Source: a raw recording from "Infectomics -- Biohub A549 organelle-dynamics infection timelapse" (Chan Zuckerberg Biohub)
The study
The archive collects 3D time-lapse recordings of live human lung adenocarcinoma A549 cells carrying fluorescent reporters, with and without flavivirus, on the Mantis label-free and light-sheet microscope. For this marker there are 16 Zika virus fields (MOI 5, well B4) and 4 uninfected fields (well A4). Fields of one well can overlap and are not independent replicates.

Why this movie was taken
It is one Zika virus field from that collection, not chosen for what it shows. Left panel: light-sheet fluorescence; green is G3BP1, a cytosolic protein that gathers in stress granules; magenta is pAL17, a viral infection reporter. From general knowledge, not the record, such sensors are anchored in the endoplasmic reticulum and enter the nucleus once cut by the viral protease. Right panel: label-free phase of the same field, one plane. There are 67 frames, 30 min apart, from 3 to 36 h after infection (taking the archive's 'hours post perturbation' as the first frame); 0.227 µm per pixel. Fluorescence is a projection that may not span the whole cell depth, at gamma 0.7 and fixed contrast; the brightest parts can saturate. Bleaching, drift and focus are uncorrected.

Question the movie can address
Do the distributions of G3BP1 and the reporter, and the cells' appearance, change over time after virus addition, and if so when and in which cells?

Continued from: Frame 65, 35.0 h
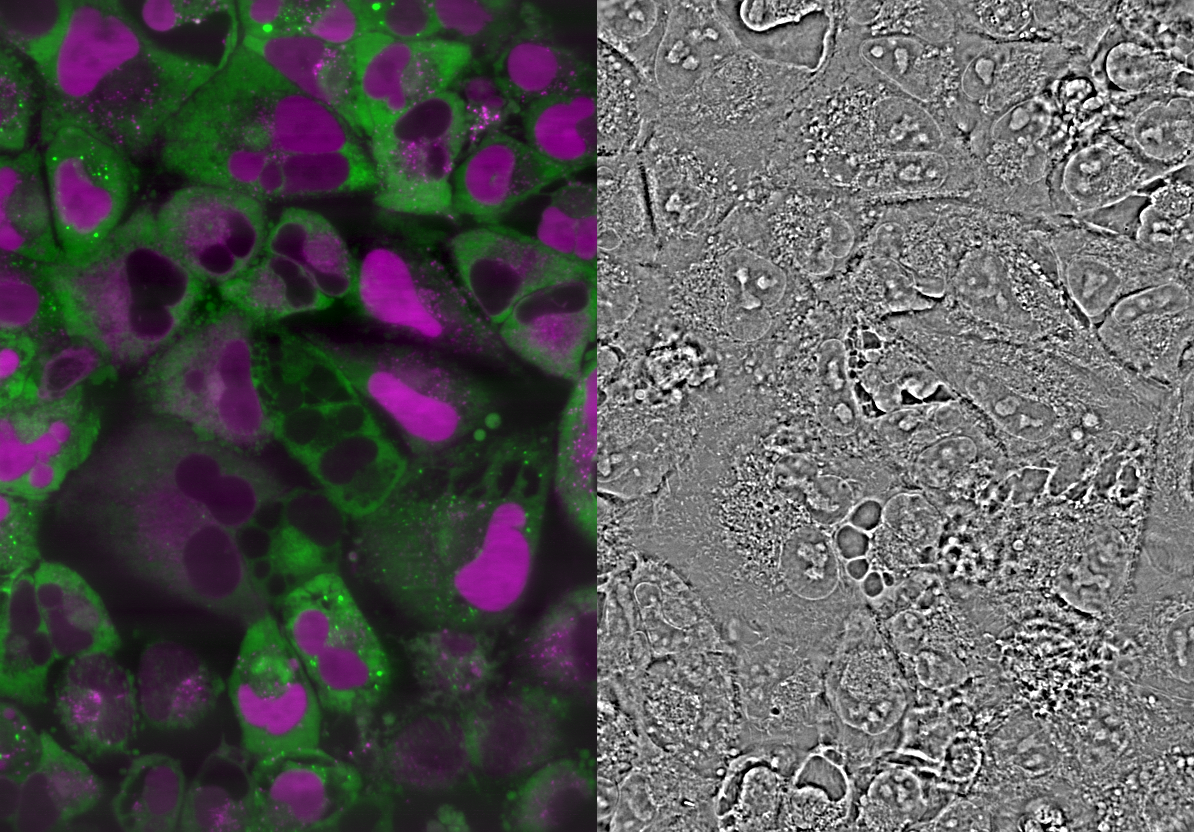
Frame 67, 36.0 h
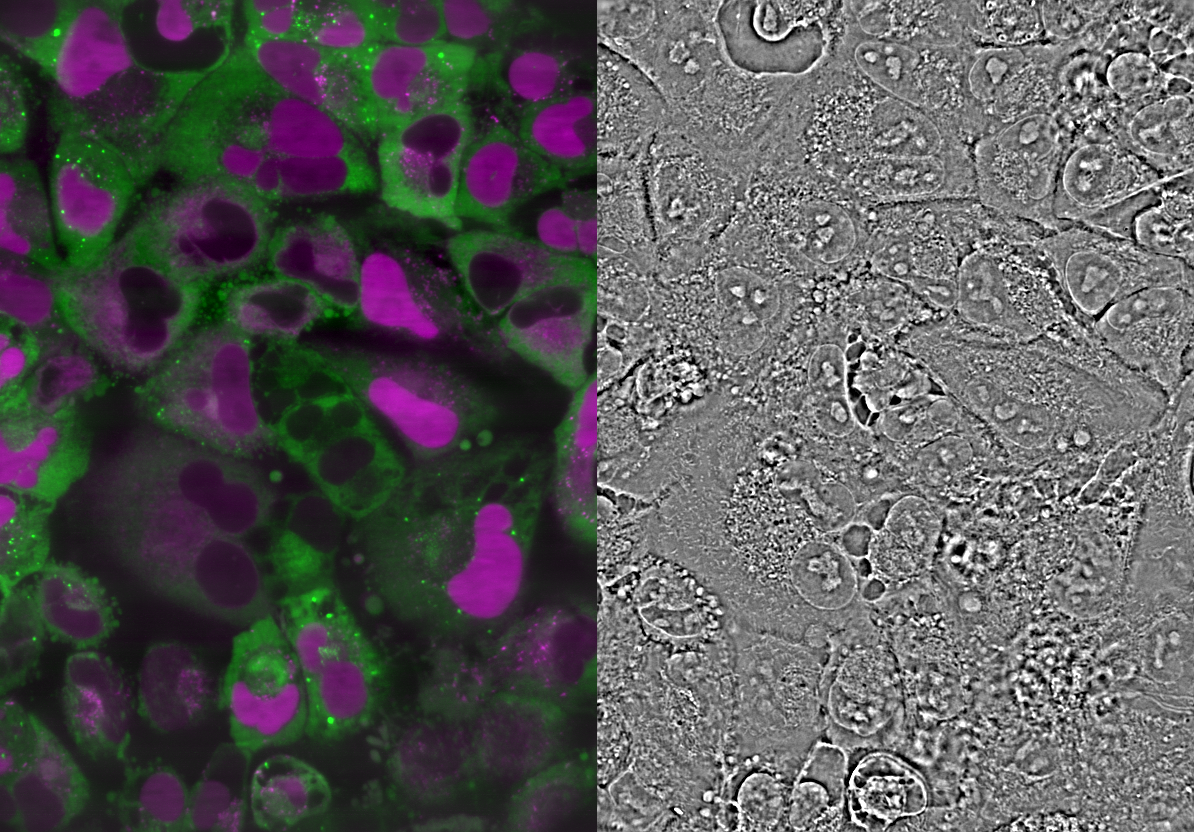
Cell collapse now reaches cells with little nuclear reporter. A lower-left cell with several low-reporter nuclear compartments gains a few G3BP1 foci by 35.5 h, then by 36 h contracts into a blebbing, G3BP1-dim body. One of the two daughters of the central multilobed cell, which had contracted at 34.5 h and partly re-spread by 35 h, shrinks again among blebs. Both may be dying, but a cell recovered from blebbing at 8.5 h and the movie ends here. Low nuclear reporter therefore does not mark a safe cell, though bystander stress could also explain this.

A protease-positive cell at the lower edge opens a space beside its nucleus by 35.5 h, then rounds up and loses most of its nuclear reporter by 36 h, suggesting a leaky nuclear envelope.

Vacuoles partly collapse in the lower reporter-poor daughters without cell loss, supporting reversible swelling, while the upper reporter-poor cell stays vacuolated. The right-edge cell keeps its nuclear reporter and dim G3BP1, so its failure is unconfirmed. Foci persist in the lower binucleate and upper-left oval cells. Four uninfected fields reach 36 h without a nuclear reporter rise, a lasting rise in foci or comparable vacuolation, so these late changes go with virus addition, although infected and uninfected cells each come from one well.

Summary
Zika translates its polyprotein at the ER, where viral protease probably frees the reporter to enter the nucleus; G3BP1 separately condenses with stalled mRNA. From 3 to 12 h the A549 cells mainly moved, closed gaps and divided, often re-forming several nuclear compartments. G3BP1 stayed diffuse and reporter mostly perinuclear, apart from a cluster already unhealthy at 3 h. Smooth nuclear reporter then rose gradually without mitosis: from about 11 h in one lower-cluster nucleus, by 15 h in several cells, and in many by 23 h, though some stayed low to 36 h. G3BP1 foci, probably stress granules, appeared from 19 to 20 h in a minority, cycling in the right-edge cell, transient in others and persisting in a few. Vacuoles spread from about 25 h and sometimes collapsed without killing the cell. From 32.5 h several protease-positive cells blebbed, fragmented or lost G3BP1, and some low-reporter cells also contracted. Division continued to about 34.5 h.

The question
Yes, all three change, in a clear order and in different cells: the 3, 7 and 12 h frames show low nuclear reporter in most cells; the 15, 18.5 and 23 h frames show uneven gain; 21.5 and 25.5 to 26.5 h show transient G3BP1 foci; 27.5 to 36 h show vacuolation, persistent foci and collapse. Gain is strongest in the lower cluster, right-edge, upper-left, elongated-cell daughters and upper cells, while several central lobed cells remain low. From 18.5 h roughly a quarter to nearly half of the measured nuclei exceed a level that at most about one in twenty exceeds in four uninfected fields, where nuclear reporter falls, G3BP1 foci show no lasting rise and comparable vacuoles are not seen. Another Zika field shows the same changes. They therefore go with virus addition, but each condition is one well, and neither cleavage nor virus is seen directly in any cell. Reporter-poor cells cannot be scored, and brief foci may be missed at 30 min intervals.

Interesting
1. Protease activity does not prevent division. A reporter-positive lower-cluster cell divided at about 17.5 h and its daughters' nuclei held reporter again by 18.5 h; a vacuolated lower-edge cell still divided at about 34 h. Infected cells might pass replication sites to both daughters. I am fairly sure of the sequence, less of inheritance; track lineages with a viral RNA or NS3 stain, plus a cleavage-resistant reporter.

2. G3BP1 condensation is uncoupled from protease onset. Most positive cells showed no foci, one cycled them at 21.5 and 25.5 to 26.5 h, and a large low-reporter cell formed them briefly at 32.5 to 33.5 h. Only about a tenth of Zika-infected Huh7 cells had TIA1 granules in other work (PMC6613768), so translation arrest and viral suppression may compete. The cycling is clear, stress granule identity probable; image every few minutes, stain for TIA1 and poly(A) RNA, and inhibit PKR.

3. Large vacuoles can collapse and leave the cell intact, as around the lower-cluster nucleus (27.5 to 31 h) and in the lower reporter-poor daughters by 36 h. Elsewhere Zika's ER-derived vacuoles end in paraptosis-like death (PMC6971992); here swelling may be a partly reversible ER state. I am confident of reversal, unsure of compartment; use SEC61B and lysosomal markers with a membrane-rupture dye.

